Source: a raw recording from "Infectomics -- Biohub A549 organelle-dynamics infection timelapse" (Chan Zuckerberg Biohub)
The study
Live A549 human lung adenocarcinoma cells carrying fluorescent reporters are imaged in 3D over time on Mantis, a correlative label-free and light-sheet microscope. With this marker the archive holds 30 Zika virus fields (five wells) and 6 uninfected fields (one well). The collection follows organelle and reporter dynamics during infection; nobody chose this field for what it shows, and it may be uneventful.

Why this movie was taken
It is one field of the Zika condition, MOI 5. Left: fluorescence, green = G3BP1 (cytosolic; gathers in stress granules), magenta = pAL17, a viral infection reporter. The record does not give its mechanism; from general knowledge, such flavivirus sensors are anchored in the endoplasmic reticulum and move into the nucleus once cut by the viral protease. Right: label-free phase of the same field, one plane. 55 frames, 30 min apart, 3 to 30 h after infection (taking the archive's 'hours post perturbation' as the first frame); 0.227 µm per pixel. Fluorescence is a projection that may not span the cells' full depth, at gamma 0.7 and fixed contrast; bright parts can saturate. Bleaching, drift and focus are uncorrected. Fields of one well may overlap.

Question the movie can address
Do the distribution and brightness of G3BP1 and the reporter, and cell shape, number and behaviour, change over these hours, and in which cells?

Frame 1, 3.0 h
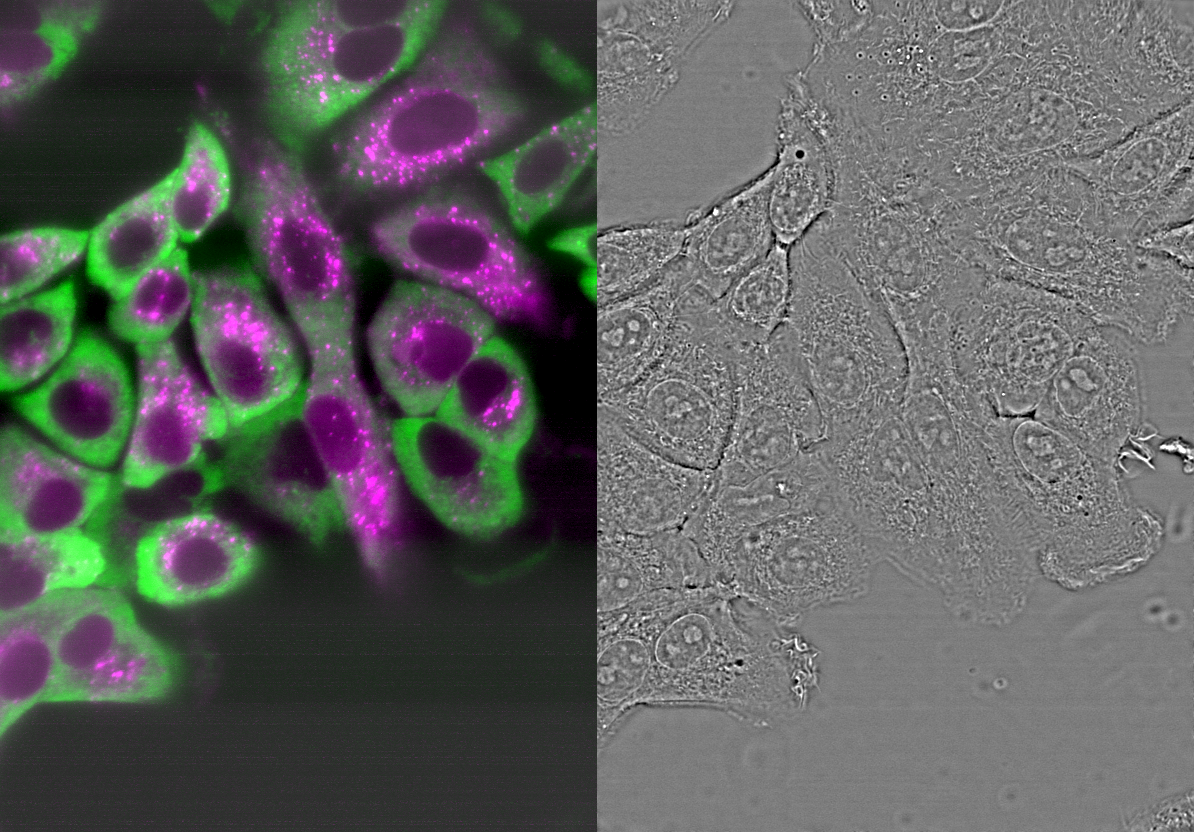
These A549 lung epithelial cells sit in a flat, loosely joined island with open substrate to spread into, and they are probably still early in the Zika cycle. In general, flaviviruses enter by endocytosis, translate their RNA at the endoplasmic reticulum and build replication sites there; the viral protease that would cut pAL17 has to be made first. G3BP1 is an RNA-binding protein that condenses with stalled mRNAs into stress granules when translation initiation is blocked, a response Zika is known to dampen. The movie can therefore ask when each cell shows reporter redistribution, and whether granules or damage accompany it.

At 3 h, G3BP1 is smooth through the cytoplasm and excluded from nuclei, with no clear granules, so these cells show no overt stress response. Its level differs widely between neighbours, probably reflecting uneven expression and cell thickness. pAL17 marks perinuclear puncta, abundant in some cells and sparse in others, over a fainter haze that includes many nuclei. The puncta may be reporter clusters or lysosomal material, and the weak nuclear signal is best taken as a baseline, since it does not clearly exceed the cytoplasm. Phase shows intact nuclei with distinct nucleoli and broad, thin lamellae at the island's edge: spread, adherent cells without visible cytopathic damage.

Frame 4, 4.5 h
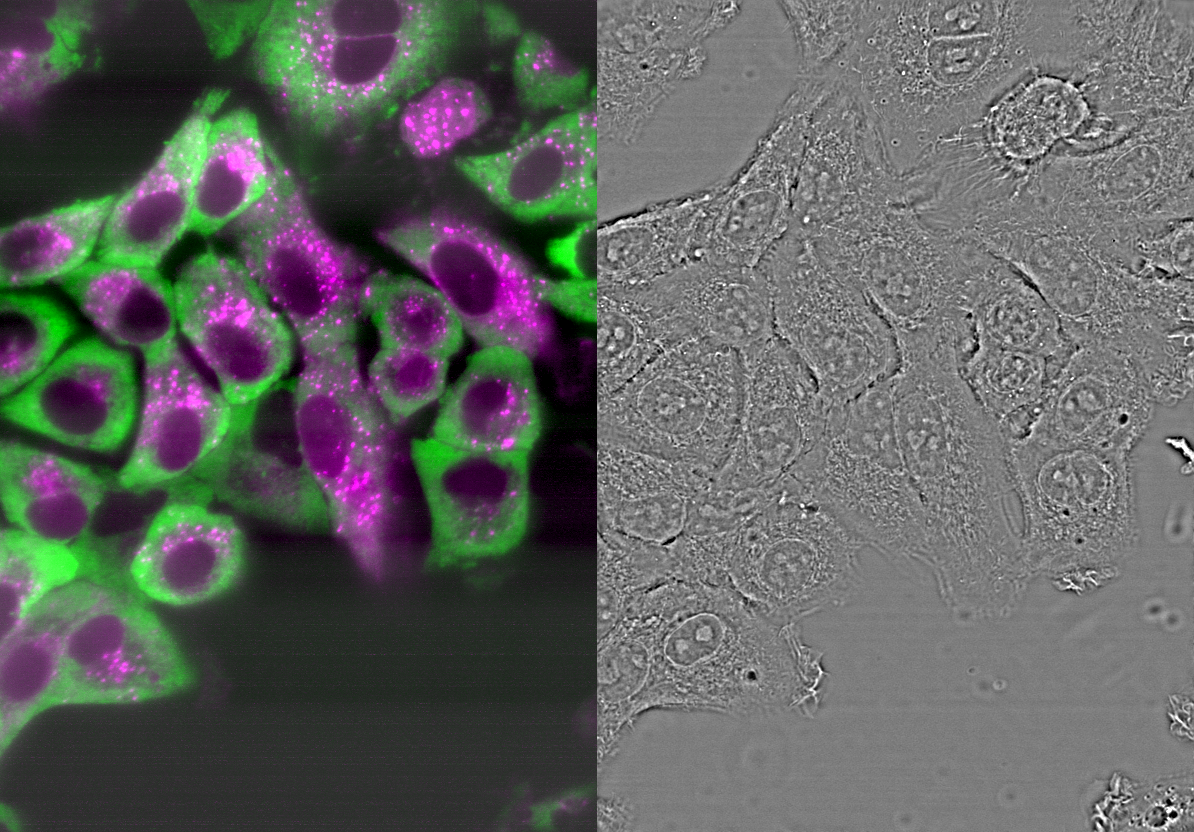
Two cells round up in this interval, and both are probably dividing. At the right of the island, one becomes a smooth, phase-bright sphere at 3.5 h with a dark centre, probably condensed chromosomes excluding both reporters, then splits into two daughters by 4.0 h. By 4.5 h these have flattened again, with weak pAL17 signal back in their nuclei. Early infection, if present, did not stop this cell cycling.

Near the top, a spread cell with high pAL17 and little G3BP1 takes a slower course. Its reporter gathers beside the nucleus, then forms a bright rim around it at 4.0 h. By 4.5 h the cell has drawn in to a compact body held by retraction fibres, with coarse pAL17 clumps and no clear nuclear exclusion. Loss of the nuclear boundary just after the rim sharpens fits nuclear envelope breakdown, and the fibres are what a rounding mitotic cell leaves attached to the substrate. Its outline is rougher than the first sphere's, so early apoptosis cannot be excluded from these frames alone.

Elsewhere, G3BP1 stays diffuse without clear stress granules, and nuclear pAL17 shows no convincing rise.

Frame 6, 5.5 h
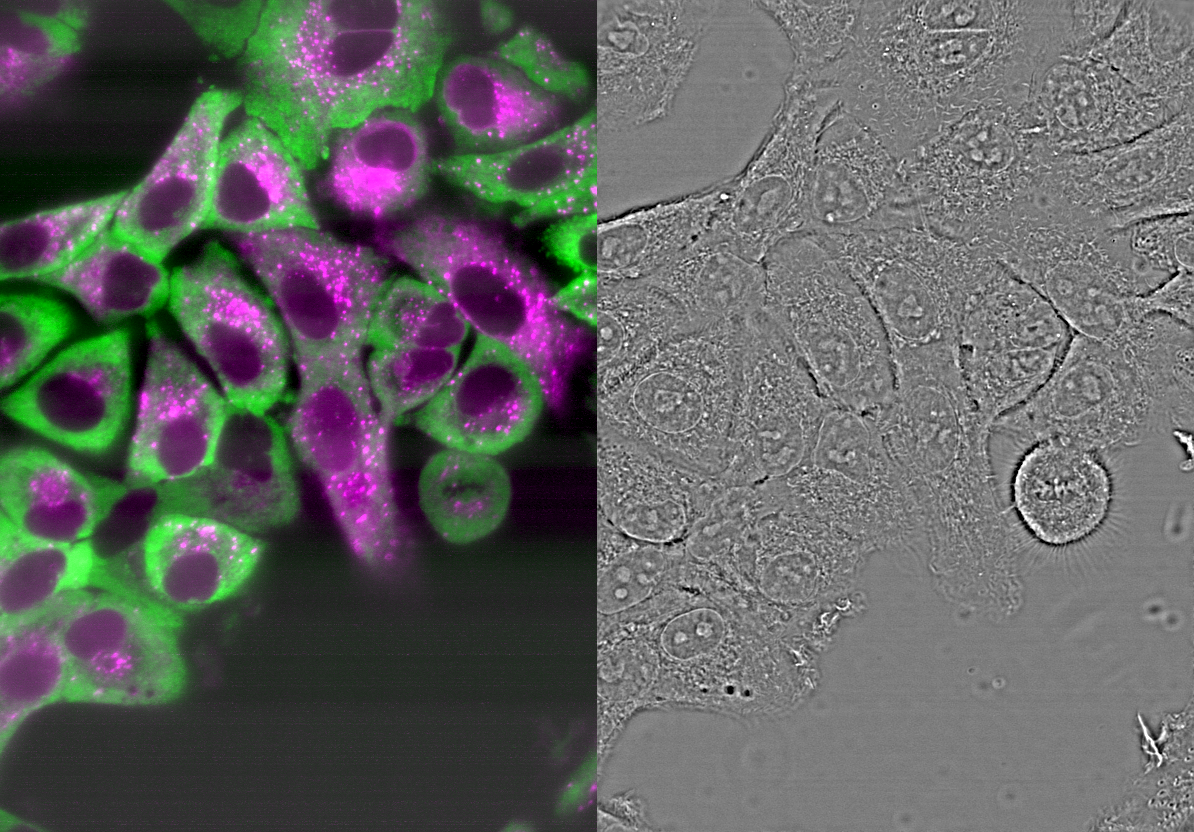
Cell division dominates this interval. The rounded cell near the top with high pAL17 and little G3BP1 has become two cells by 5.0 h. By 5.5 h both are respreading, with smooth nuclei that exclude the reporter and dense pAL17 gathered to one side. That cluster probably reflects endoplasmic reticulum and other membranes regrouping beside the re-formed nuclei. Both daughters share their mother's unusual reporter balance, which supports the lineage.

A third cell, at the island's lower right edge, enters mitosis. Still flat at 5.0 h, it is a sphere at 5.5 h, anchored by radial retraction fibres. A central bar excludes G3BP1, with pAL17 puncta on both sides, so it is probably in metaphase, with vesicles sorted toward the spindle poles.

Three divisions show that Zika exposure has not blocked the cycle in these cells. Elsewhere G3BP1 forms no clear stress granules and nuclear pAL17 shows no convincing rise.

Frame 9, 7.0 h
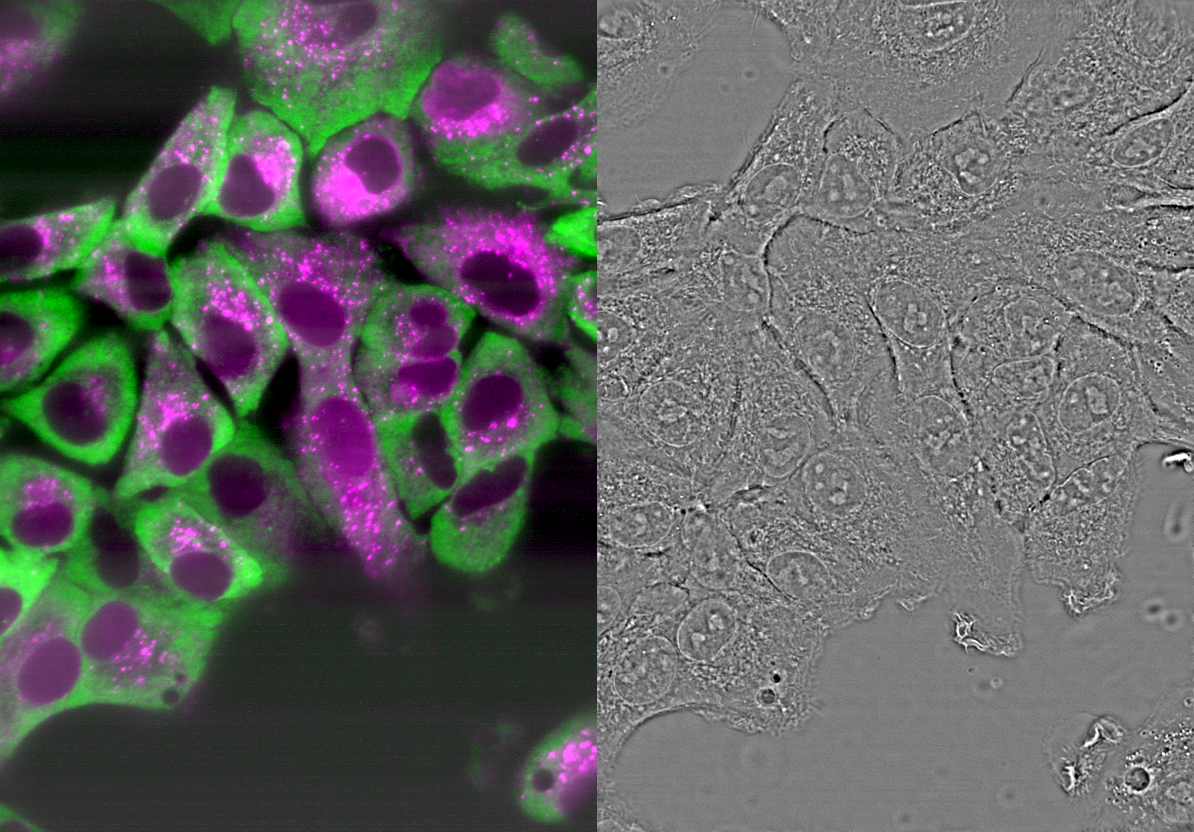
The third mitosis completes, and its daughters rejoin the epithelial island within about an hour. The metaphase sphere has become two cells by 6.0 h, each with a small, compact nucleus. By 6.5 h both nuclei have enlarged, probably through chromatin decondensation and nuclear import, and the cells are flattening as adhesions re-form. At 7.0 h one daughter is wedged among neighbours while the other extends a ruffling edge into free substrate. Both have few pAL17 puncta, like their mother.

Other edge cells also ruffle. The one at the island's lower left advances and now holds rounded vacuoles that exclude G3BP1, and a cell entering from the lower right has a similar one. Macropinocytosis is a plausible source, though uptake was not seen.

G3BP1 remains diffuse. The elongated cell at the lower edge has one of the strongest nuclear pAL17 signals, but it was already high at 5.5 h. One of the pAL17-rich daughters near the top also looks brighter over its nucleus; overlying cytoplasm could explain that, so neither yet shows protease cleavage.

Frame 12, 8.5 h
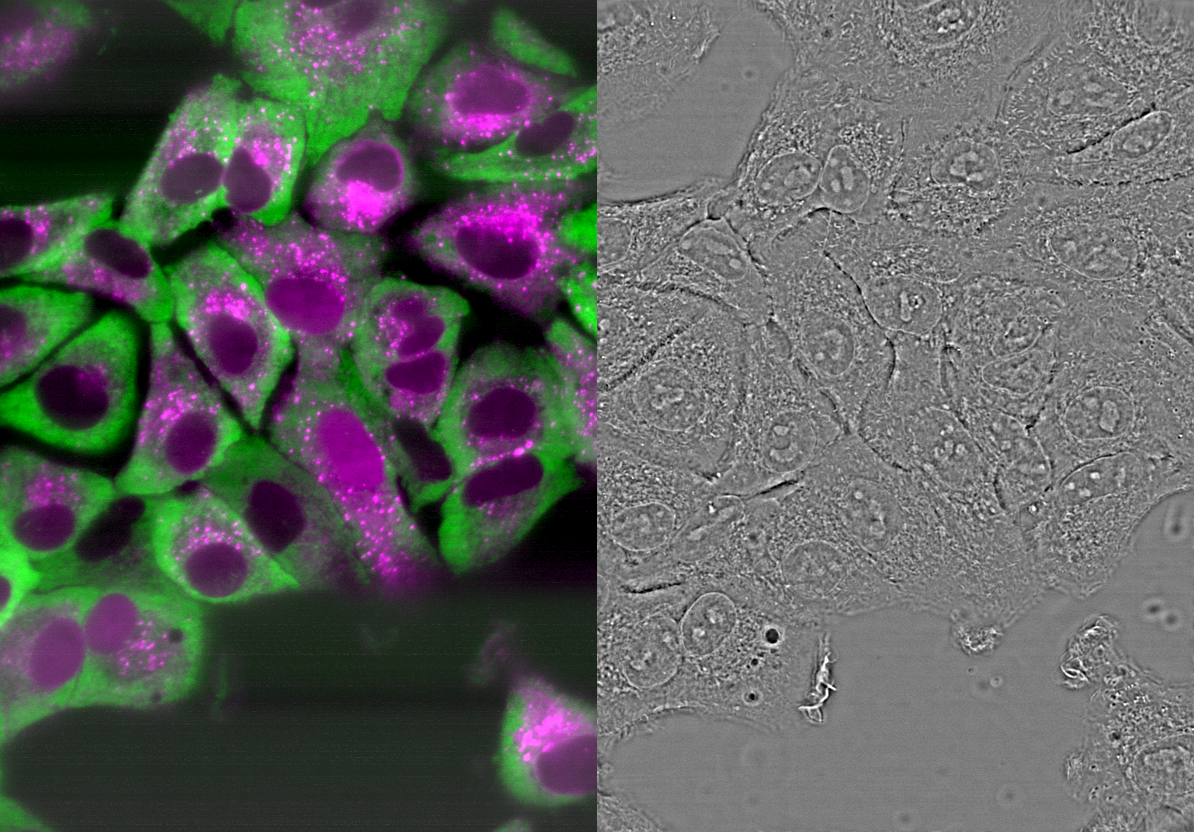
Two adjoining cells in the centre of the island, both low in G3BP1, now give the first reasonable hint of pAL17 moving into nuclei. In the elongated cell, nuclear reporter climbs at each time point from 7.0 to 8.5 h, by about a third, until it stands above much of the surrounding cytoplasm. The cell above it starts much dimmer, with its nucleus darker than its cytoplasm, and climbs in parallel by a similar proportion. Most neighbouring nuclei stay dark, so a field-wide brightness shift is unlikely. Viral protease cutting the reporter's membrane anchor would fit; changes in expression or nuclear thickness remain possible. Cytoplasmic puncta persist, so any release is partial. The lower-left edge cell's nucleus also begins a slower rise.

The pAL17-rich daughter near the top goes the other way: its nucleus darkens inside a distinct perinuclear rim, supporting overlying cytoplasm as the earlier source.

G3BP1 stays diffuse, without clear stress granules. Edge cells keep ruffling, and the lower-right cell's large vacuole is no longer evident, compatible with macropinosome turnover, though drift out of focus could also hide it.

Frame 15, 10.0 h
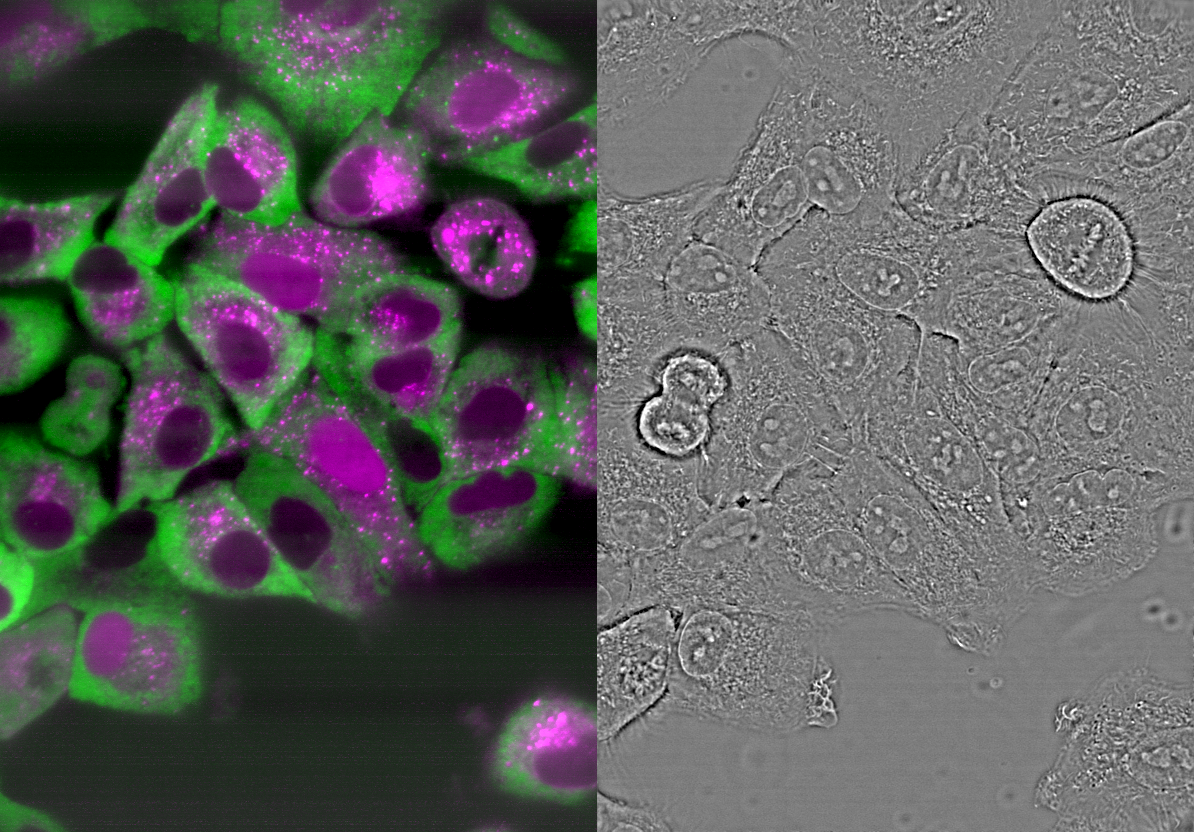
Mitosis again drives the largest changes, with two cells clearly dividing and a third probably entering. The G3BP1-rich cell at the left of the island loses its sharp nuclear exclusion by 9.5 h, as expected when the nuclear envelope breaks down, and by 10.0 h a cleavage furrow separates two lobes. The pAL17-rich cell at the right still has an intact nucleus at 9.5 h, then rounds up on radial retraction fibres with a dark central bar, probably a metaphase plate ringed by coarse reporter puncta. At the lower left edge, one cell pulls away from its partner and its nuclear outline dissolves, probably early mitosis.

Nuclear pAL17 keeps climbing in the two central cells, by about a fifth in each since 8.5 h, while dark neighbouring nuclei do not brighten. The lower-left edge cell that is not dividing follows the same slow course. Three nuclei rising together beside flat ones strengthens the case for local reporter release, though cleavage itself is not shown. The nucleus of the upper right cell brightens modestly, though overlying cytoplasm could contribute. G3BP1 forms no clear stress granules. The lower-left vacuoles shrink and disappear, supporting macropinosome turnover.

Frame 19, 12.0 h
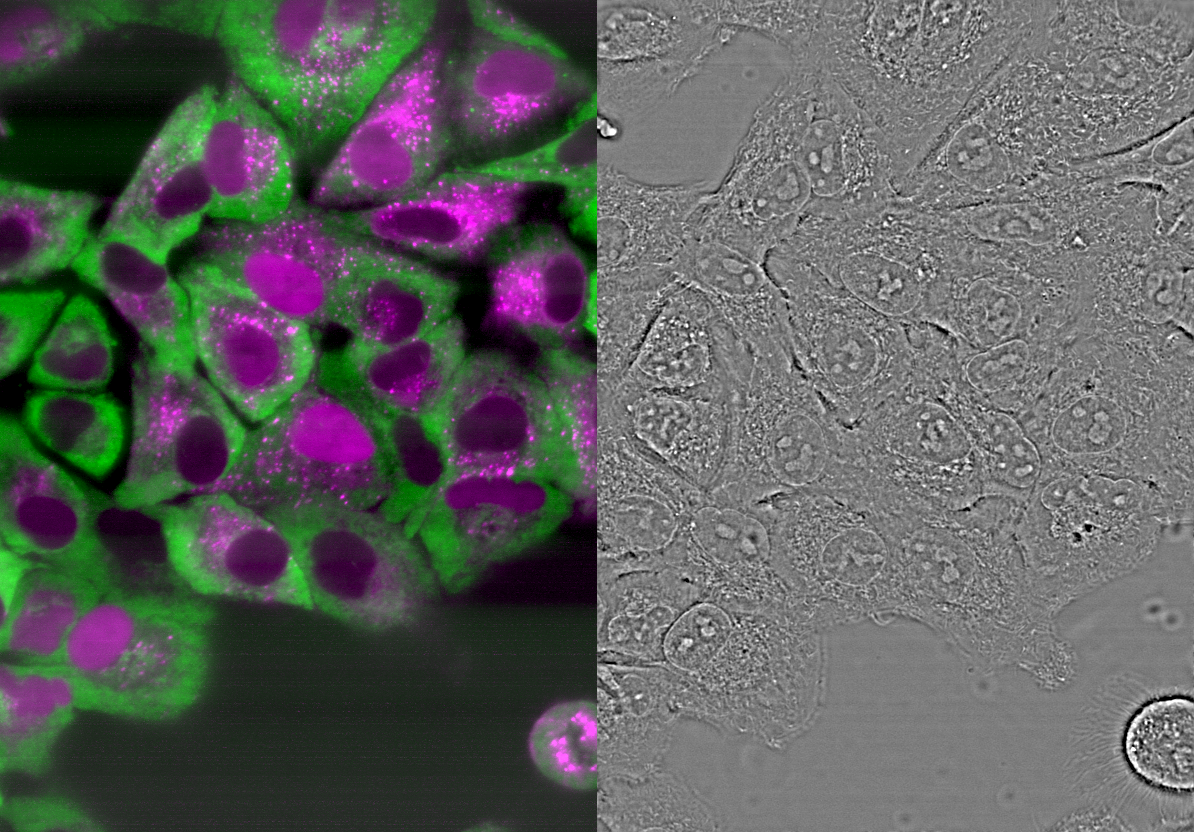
Nuclear pAL17 now rises outside the central pair, which strengthens the case for reporter release by the viral protease. In the pAL17-rich daughter near the top, the nucleus is dark at 10.5 h and brightens through 12.0 h; the signal is smooth and bounded by the nucleus while the puncta lie to one side, so overlying cytoplasm is a weaker explanation this time. The G3BP1-rich cell at the upper left follows faintly, the lower-left edge cell keeps rising, and the upper central nucleus catches up with its elongated partner.

G3BP1 also begins to gather beside some nuclei, in streaks in the large cell at the top and in a patch that dents the nucleus in the small left-hand daughters. Zika is known to concentrate endoplasmic reticulum into a perinuclear replication compartment [PMC10754076], where G3BP1 can localise [PMC6613768]; that would fit, but nothing here marks viral membranes. No sustained granules form.

All three mitoses complete. The daughters of the pAL17-rich metaphase cell rebuild dark nuclei despite dense cytoplasmic reporter, one of them initially lobed, so division alone does not load nuclei. The lower-left daughters do regain nuclear signal, perhaps by reimporting soluble reporter. At 12.0 h the lower-right cell rounds up, probably entering mitosis.

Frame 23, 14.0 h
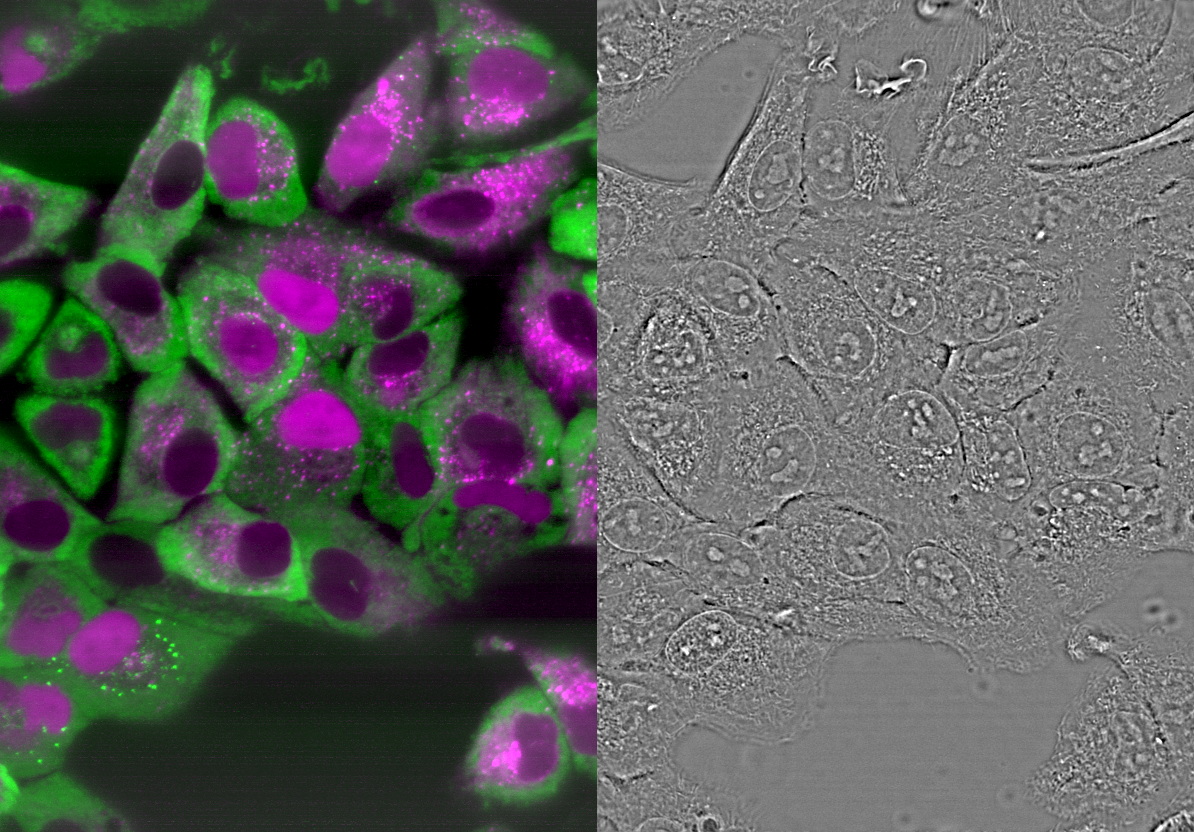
G3BP1 now condenses into probable stress granules, the first clear ones in this movie and only in a few cells. The large cell at the top forms scattered granules at 12.5 h, and most disperse by 13.5 h. The lower-left edge cell forms them at 13.0 h and still holds a ring of bright granules at 14.0 h, with a few appearing in its neighbour below. All three have nuclear pAL17, so one plausible cause is viral double-stranded RNA activating PKR, which blocks translation initiation. The central pair, with the strongest nuclear reporter, forms none, so the two signals are not tightly coupled.

The pAL17-rich daughter near the top keeps gaining nuclear reporter, supporting continued release.

Between 13.5 and 14.0 h the large top cell vacates its area, leaving G3BP1-bearing remnants and retraction fibres. Rounding for mitosis, retraction or death all remain possible. The lower-right cell has divided by 12.5 h and its daughters respread.

